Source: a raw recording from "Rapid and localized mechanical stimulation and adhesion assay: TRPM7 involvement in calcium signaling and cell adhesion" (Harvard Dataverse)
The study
The authors vibrate a soft gel beside human umbilical vein endothelial cells (HUVECs) with a glass probe and record intracellular calcium. One series varies the gel coating, and so adhesion; another compares TRPM7 siRNA with non-targeting siRNA.

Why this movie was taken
It is one of many single-field recordings in the coating series, made to compare calcium across adhesion conditions; it was not picked as an example. Here the 20 kPa polyacrylamide gel had no crosslinker or fibronectin, and no siRNA was used (from the file name). Left: DIC. Right: same field, YPet/ECFP ratio of the Cameleon sensor, higher meaning more calcium (log scale: blue <=1.5, cyan 2.0, green 2.7, yellow 3.7, red >=5). Brightness follows sensor fluorescence; colour in dim areas is unreliable. 40x widefield, 37 °C, about 0.4 µm per pixel (inferred). The 19 frames are uneven: 0-120 s every 30 s, then 302, 306, every 10 s from 306 to 396, then every 30 s to 486 s. The stimulus (about 207 Hz, probe nominally 6 µm from the cell edge) fell in the 120-302 s gap and was not filmed; its exact time, the probe position and the targeted cell are not given. Channels were smoothed, background-subtracted and aligned, without bleach or drift correction.

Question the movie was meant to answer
Does the calcium ratio differ before and after the vibration in a cell on uncoated gel, and if so where and for how long?

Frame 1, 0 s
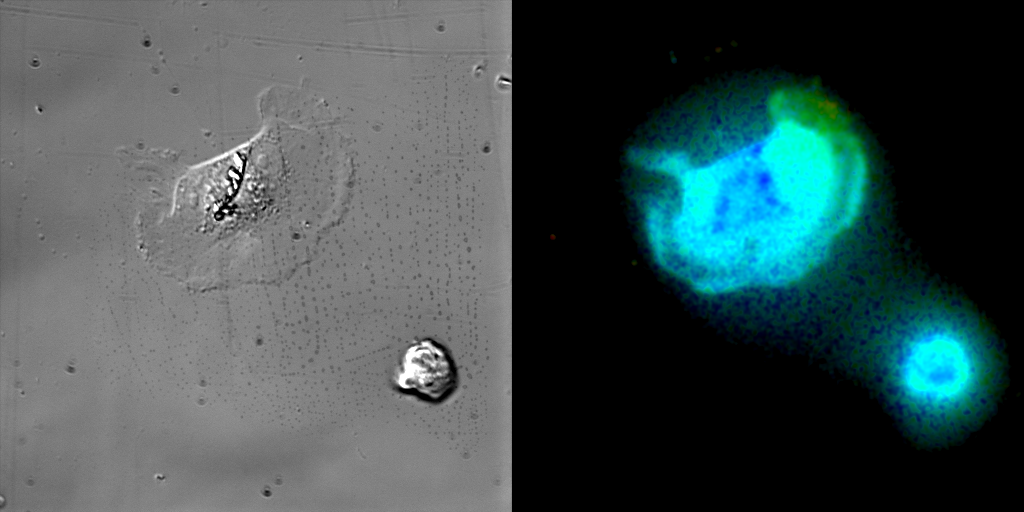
The system is a human endothelial cell holding most of its cytosolic calcium low, with the Cameleon sensor reporting it: calcium binding folds the sensor and increases energy transfer from ECFP to YPet. In endothelial cells generally, pumps in the plasma membrane and ER hold resting calcium near 100 nM, so opening of mechanosensitive channels such as TRPM7, or store release through IP3 receptors, can raise it quickly. The vibration will test whether force reaches such pathways when the gel carries no fibronectin for integrins to grip.

The larger cell is nevertheless well spread, roughly 85 by 95 µm, with a thin, broad lamella around a thick granular centre and a smooth concave edge that suggests contractile tension between two anchored protrusions. It has therefore found some attachment, perhaps through serum proteins or its own secreted matrix. Its rounded neighbour has little visible spreading, so it may be weakly attached, detaching or unhealthy.

Most cytoplasm sits near a ratio of 2, but the spread cell is probably not fully at rest. The thin upper protrusion at one end of the concave edge reads about 2.8, falling smoothly to about 2.2 in the well-labelled lamella next to it. The value in the dim protrusion is uncertain, yet a gradient that continues into bright cytoplasm fits a local calcium elevation better than background. The slightly lower ratio over the organelle-rich centre could reflect thickness or autofluorescence.

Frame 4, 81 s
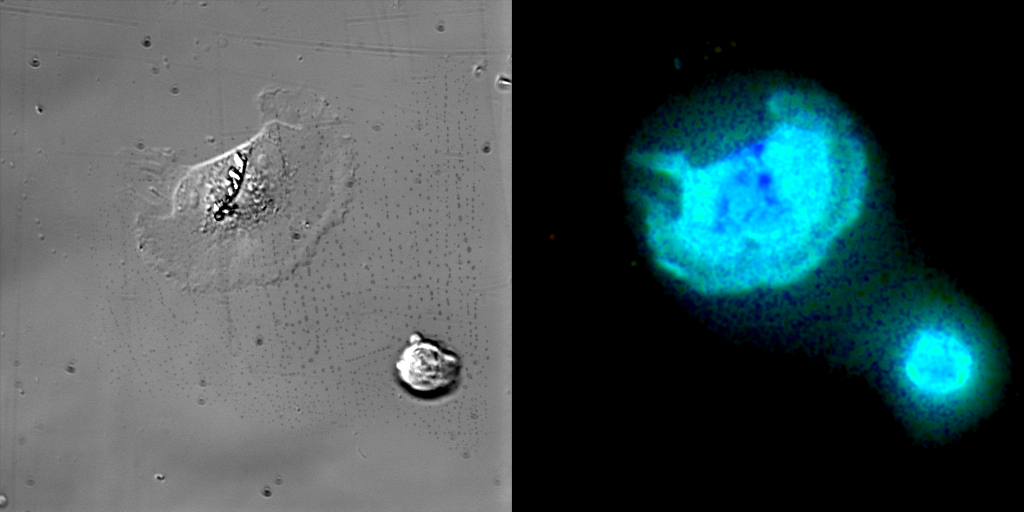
The spread cell clears a local calcium elevation before any vibration. By the acquisition schedule the labels 27, 54 and 81 s mean 30, 60 and 90 s. The ratio in the upper protrusion is still about 2.7 at 30 s and reaches the level of the rest of the cell by 60 s, where it stays. The well-labelled lamella next to the protrusion falls with it, from about 2.2 to 2.0, while its sensor brightness is unchanged, so fading background in the dim tip cannot explain the change. Pumps, buffers and diffusion have probably removed calcium after a local influx or store release stopped. Because the stimulus has not yet come, this is spontaneous activity.

The spread cell also remodels its margin: the thin arm beside the notch at one end of the concave edge shortens by 2 to 3 µm, probably under actomyosin tension against weak attachments.

The rounded neighbour changes its surface bulges from frame to frame, consistent with blebbing of a contractile cortex, while its ratio shows no sustained rise. Blebbing suits weak adhesion but cannot exclude early injury. The pre-stimulus baseline is therefore not flat.

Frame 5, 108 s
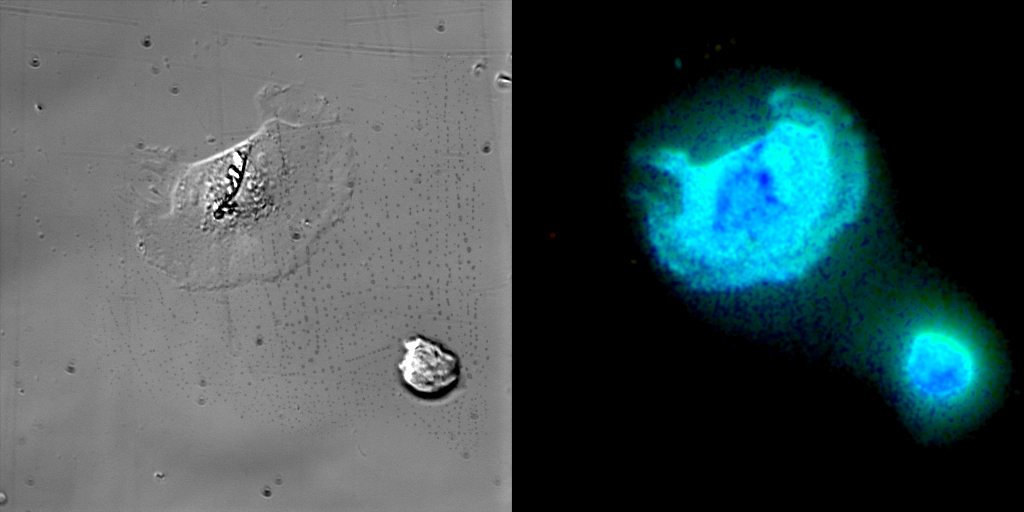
The spread cell stays near its resting calcium as the unstimulated period ends, while its weakly held edge keeps retracting. The thin arm beside the notch, on the side away from the upper protrusion, becomes shorter and blunter, and the notch beside it opens further, probably as actomyosin tension pulls on adhesions that are failing without a fibronectin coating. The upper protrusion and most of the broad convex lamella hold their positions, so the retraction is local and the cell is not detaching as a whole. The protrusion stays at the resting ratio, so the elevation it carried at the start has not returned.

The rounded neighbour takes back the small bulge it showed at 81 s and becomes more angular, which fits continued blebbing and cortical contraction.

The ratio falls slightly along the outer convex margin and in part of the rounded cell, yet rises faintly along the concave edge and the neighbour's opposite rim. Paired changes of a few percent on opposite edges of both cells suggest slight channel misalignment more than calcium signals.

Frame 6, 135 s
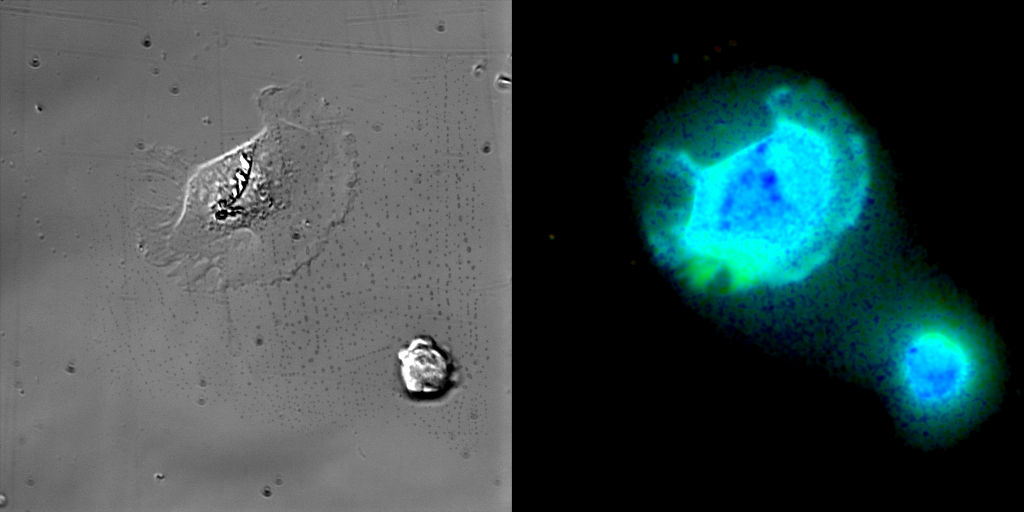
The spread cell now has a local calcium elevation and a deforming margin. This frame falls after the unfilmed vibration: by the acquisition schedule, the labels 108 s and 135 s mean about 120 s and 302 s, and imaging resumed at once after the probe was lifted. In the convex lamella across the cell body from its concave edge, the ratio has risen from about 1.9 to 2.3 to 2.4. The rise fades inward through well-labelled cytoplasm, while the rest of the cell and the rounded neighbour stay near 2, so background or misalignment is unlikely. A rise confined to one margin resembles the local responses that a minority of HUVECs on fully coated gels gave close to a similar vibrating probe [PMC3203865].

Radial folds and a dim indentation have appeared at the same margin, so the membrane there is deforming or retracting. Local calcium entry through stretch-sensitive channels, or a small membrane lesion, could explain both, with pumps and buffers limiting the spread. The timing and the deformation make a response to the vibration plausible, but without the probe position a spontaneous event remains possible.

The notch, which adjoins this site, has also widened from under 80 to about 200 µm² into a second taut concave edge as thick cytoplasm withdrew from the flank. That is much more withdrawal than in the whole baseline, though it has had longer to develop.

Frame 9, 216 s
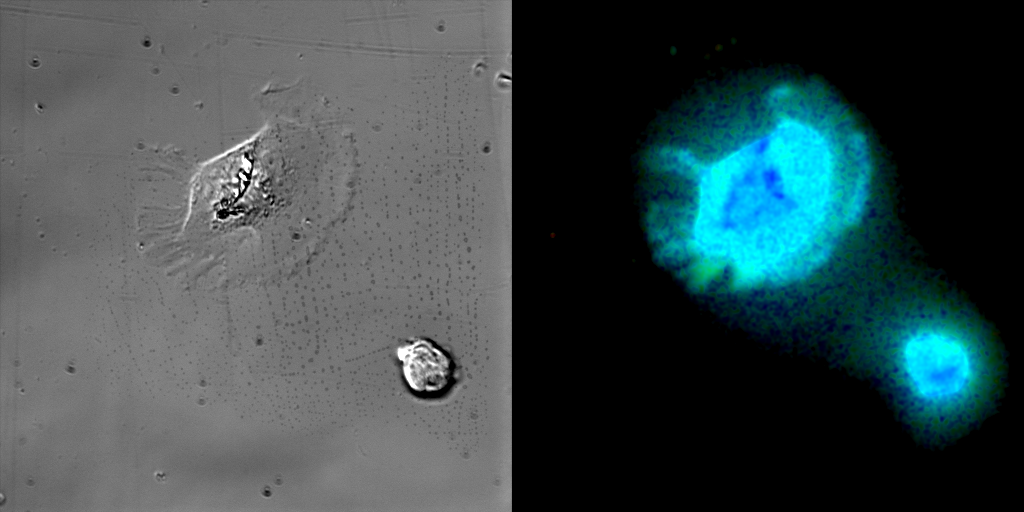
The spread cell is clearing its local calcium elevation while the flank beside it thins. By the acquisition schedule these labels cover about 302 to 326 s. The ratio at the margin edges up to about 2.4 to 2.6 at 306 s as the cytoplasm just inside already begins to fall, shrinks toward the margin by 316 s, and now survives mainly in dim strips beside the indentation, near 2.2, where it is least reliable. The well-labelled cytoplasm just inside is back near 2. Most of the recovery therefore takes some 20 s: plasma-membrane and ER pumps, with diffusion into the larger cell body, probably outpace an influx that has slowed or stopped.

This recovery, with no wave through the cell and most of the sensor retained, argues against a large unsealed membrane lesion; brief channel opening or a small resealed tear still fits.

The indentation outlasts the calcium and deepens. Along the neighbouring flank the lamella loses nearly a fifth of its sensor signal in 24 s, several times the pre-stimulus rate, and fine radial strands become clearer, consistent with retraction fibres left as cytoplasm drains back, although a slight focus shift may contribute. Weak attachments there may have been loosened by the vibration, or by the contraction already under way.

The rounded neighbour reshapes its blebs without a comparable calcium rise.

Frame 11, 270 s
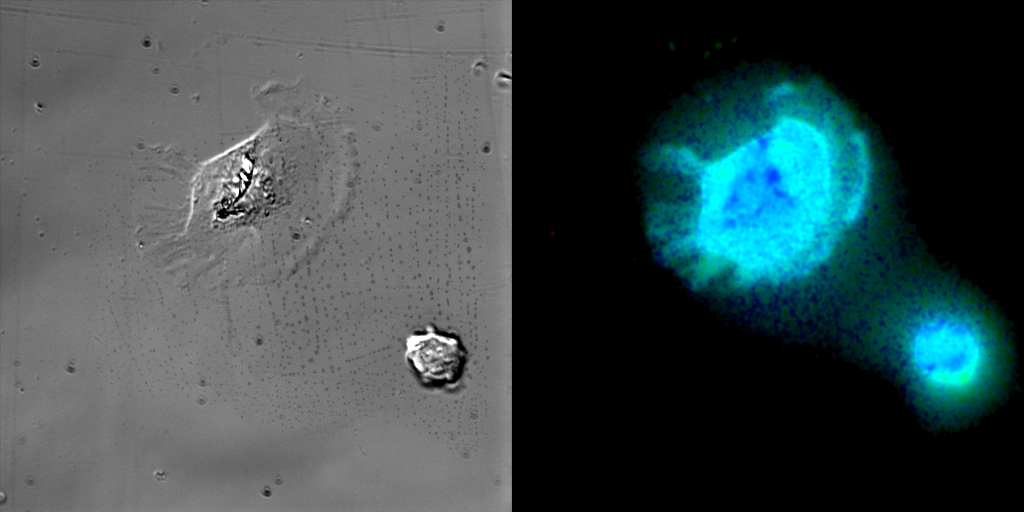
The spread cell is now almost back to its resting calcium. By the schedule this interval is about 326 to 346 s, and the remaining raised strips beside the indentation fade further while the well-labelled lamella stays near a ratio of 2. No second rise appears, so influx has probably stopped or fallen within what pumps can handle. The indentation persists, so the margin has not recovered its shape as the calcium did. The fine radial strands look smoother, but focus may have changed.

The rounded neighbour is the more active cell: in the last 10 s or so it shifts about 5 µm and rearranges into a ring of small blebs, while the spread cell and gel stay in place. It is therefore loosely attached, and rolled or slipped through its own blebbing or fluid drag. Its ratio rises along the trailing rim but falls along the leading one, as expected if it moved between the two channel exposures, so this is not good evidence of calcium entry.

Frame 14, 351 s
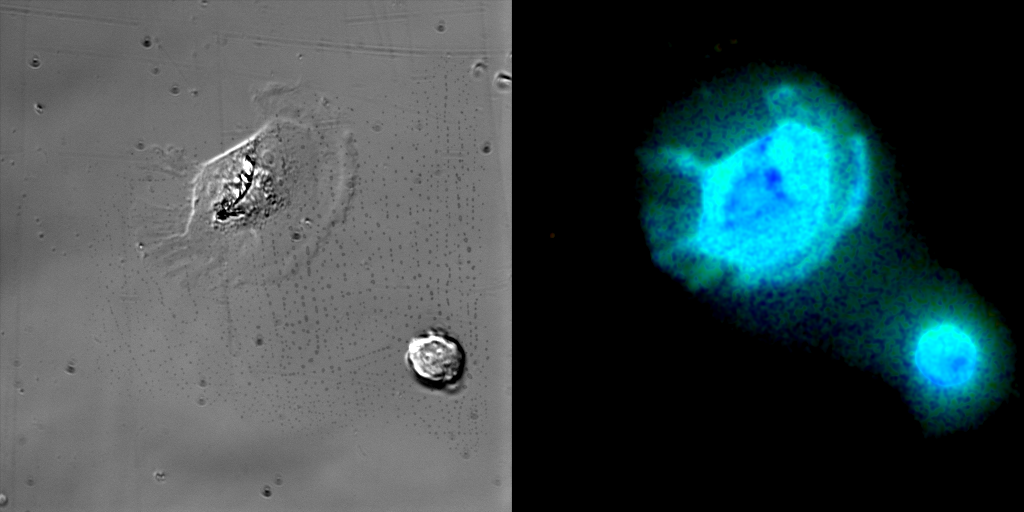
The spread cell holds its resting calcium: by the schedule this interval is about 346 to 376 s, and the well-labelled lamella stays near a ratio of 2 with no second rise. The faint raised strip beside the indentation persists near 2.1 but is too dim to show continuing influx.

Its margin is still remodelling on one side and has settled on the other. Along the outer convex edge, a rim of sensor-filled cytoplasm becomes brighter, broader and more continuous, with a thin zone between it and the cell body, probably a ruffle or thickened edge. The thin flank beside the second concave edge, which lost sensor signal quickly after 302 s, now hardly changes; its signal approaches a plateau with a time constant of about 20 s. The withdrawal has therefore stalled with the residual attachments, marked by the radial strands, still holding. Such a decay is what a tensed sheet would show when it relaxes onto its remaining anchors, and it suggests a disturbance near the time of the vibration, though focus settling after the probe was lifted could contribute.

The rounded neighbour stops shifting, loses most of its small blebs and becomes smoother, so its cortex has probably recovered the blebs it extended. Its strong opposite-rim ratio difference disappears within one frame, as expected for motion between exposures, which strengthens the case against calcium entry there.

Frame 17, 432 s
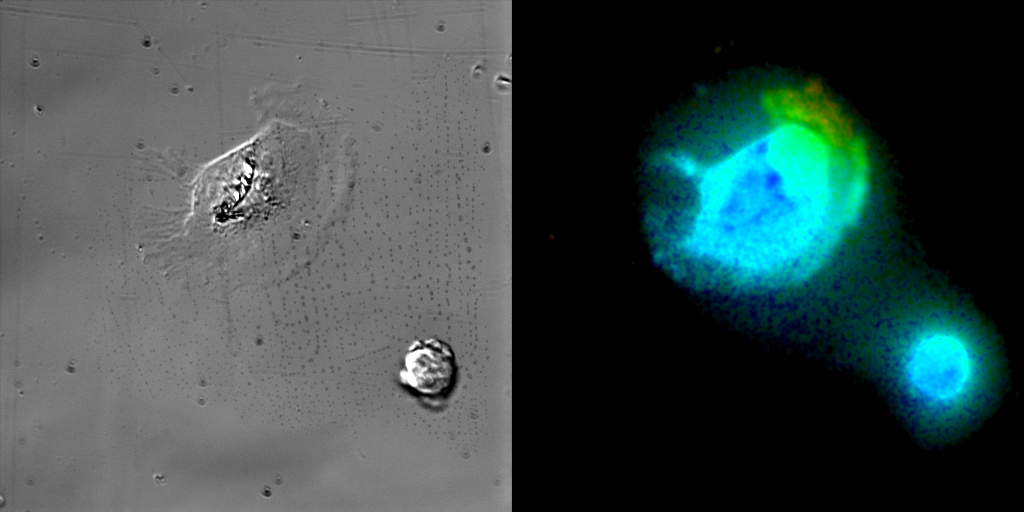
The spread cell starts a second local calcium rise at a new site. By the schedule this interval is about 376 to 426 s. Within 10 s the ratio climbs in the upper protrusion and adjoining convex lamella, then spreads along the rim and more weakly into well-labelled cytoplasm, where it reaches about 2.6 next to the protrusion. It is still high 40 s after it appeared, while the far half stays near 2. The steep inward gradient fits local entry, or release from nearby ER stores, outpacing pumps and diffusion. Values near 4 to 5 in the dim outermost part are less certain.

Because this rise began at least 74 s after vibration, a direct response is unlikely. It occupies the same protrusion, with the same inward gradient, as the elevation that cleared before the stimulus, so this end of the cell is probably a recurrent site of self-generated calcium activity, driven by its own tension or by spontaneous channel opening. The smooth start gives no sign that the first post-stimulus site seeded it: the two lie about 80 µm apart and no signal travels between them.

At the first site the residual strip disappears, its indentation becomes indistinct and sensor-filled cytoplasm starts to return, suggesting recovery there. The rounded neighbour blebs and moves back about 5 µm toward its earlier position without a sustained calcium rise.

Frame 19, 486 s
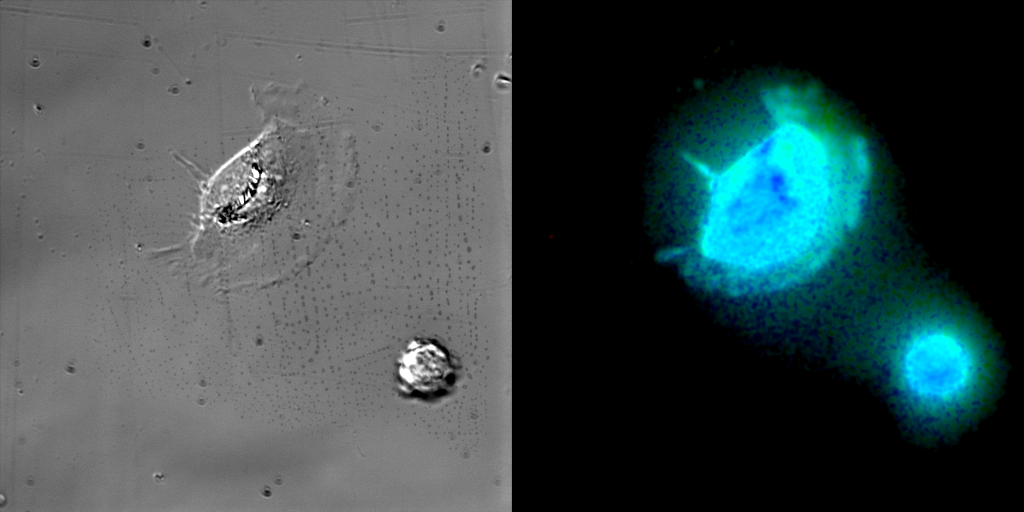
The spread cell largely clears its second calcium rise, then retracts its weakly attached flank. By the schedule this interval is about 426 to 486 s. By 456 s the rim is back near a ratio of 2, but the upper protrusion stays at about 2.3 and the adjoining lamella at about 2.1, and neither falls much further by 486 s. The main event therefore lasted roughly 40 to 80 s, and its reversal again suggests that influx or release fell and pumps caught up, leaving a small residual elevation at this site.

Between 456 and 486 s, the thin lamella beside the second concave edge collapses by about 9 µm, leaving discrete spikes, probably retraction fibres held by residual adhesions. The thick cytoplasm's corner pulls in, straightening the edge. Actomyosin tension probably broke failing attachments; no local calcium rise precedes this in the sampled frames, so a calcium trigger at the flank is unsupported. Nearby, the lamella keeps refilling the first calcium site, so collapse and recovery proceed side by side.

The rounded neighbour keeps blebbing near resting ratio. The post-stimulus calcium differences were local and transient; the first fits a response to the vibration in timing and decay, but the unfilmed gap and the spontaneous activity at the upper protrusion prevent firm attribution.

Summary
A spread endothelial cell holds calcium low with pumps while actomyosin tension pulls on a margin weakly attached to uncoated gel. Times here follow the acquisition schedule. From 0 to 120 s most cytoplasm stays near a ratio of 2, but the upper protrusion and adjoining lamella begin with a local calcium elevation that clears between 30 and 60 s, while the flank notch slowly opens. At 302 s, after the unfilmed vibration, the convex lamella beside that flank shows a local rise to about 2.3 to 2.4 with folds and a new indentation. It peaks at 306 s, shrinks by 316 s, and by 326 s only dim residual strips remain. Over the same period the adjoining flank thins quickly, then stalls with a time constant of about 20 s. A second rise begins between 376 and 386 s in the upper protrusion, is still high at 426 s and is mostly cleared by 456 s. Neither rise crosses the cell, so removal and buffering probably contain local entry or release. Between 456 and 486 s the flank collapses onto spikes. The rounded neighbour blebs and shifts without a convincing calcium rise.

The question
Partly. The calcium ratio does differ after the vibration, but only locally in the spread cell: in the convex lamella at 302 and 306 s (labels 135 and 162 s) compared with 120 s (label 108 s). The rise is about 20 to 25 percent at the margin, and well-labelled cytoplasm there is back near baseline by 326 s (label 216 s). Imaging resumed at once after the probe was lifted, so this is probably the first 20 to 25 s of any response, though the exact delay is not logged. Two other cells recorded on uncoated gel also show their highest ratio in the first frame after the stimulus, one in a larger local patch that mostly fades in about 25 s and one weakly over the whole cell; a third shows no such transient. That supports, but does not prove, a mechanical response here. The 386 to 426 s rise occurs too late and at a site already active before the stimulus, so it should not be counted as a response. With no probe position or unstimulated control, one movie cannot establish causation.

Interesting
1. The upper protrusion carries a local calcium elevation before the stimulus and again late, so it is probably a recurrent site of spontaneous calcium entry or release. Confidence is good for both events, because each extends into well-labelled lamella, and low for the source. A cell on fully coated gel also shows a late rise far from its first site, so late local rises are not peculiar to weak adhesion. Fast imaging of unstimulated cells with a membrane-targeted sensor, with and without external calcium or TRPM7, would test the source.

2. The first site loses most of its calcium rise within about 20 s, yet its indentation deepens for some 40 s, then refills from about 376 s; by 486 s sensor-filled lamella occupies it again. Brief entry or a resealed tear may have triggered slower cortical repair. The sequence is fairly secure, the cause is not. Membrane-impermeant dye and actin imaging through the stimulus would separate these.

3. The first rise adjoins the flank that thins fastest just after 302 s, while the second lies at the other end of the cell. The vibration may therefore have strained one weakly held margin, producing both calcium entry and loosening, with the protrusion acting independently, as calcium flickers do at the front of migrating cells [PMC4421034]. Confidence is low from one cell, and focus settling may add to the thinning. Recording the probe position, with adhesion markers and myosin inhibition, would test it.

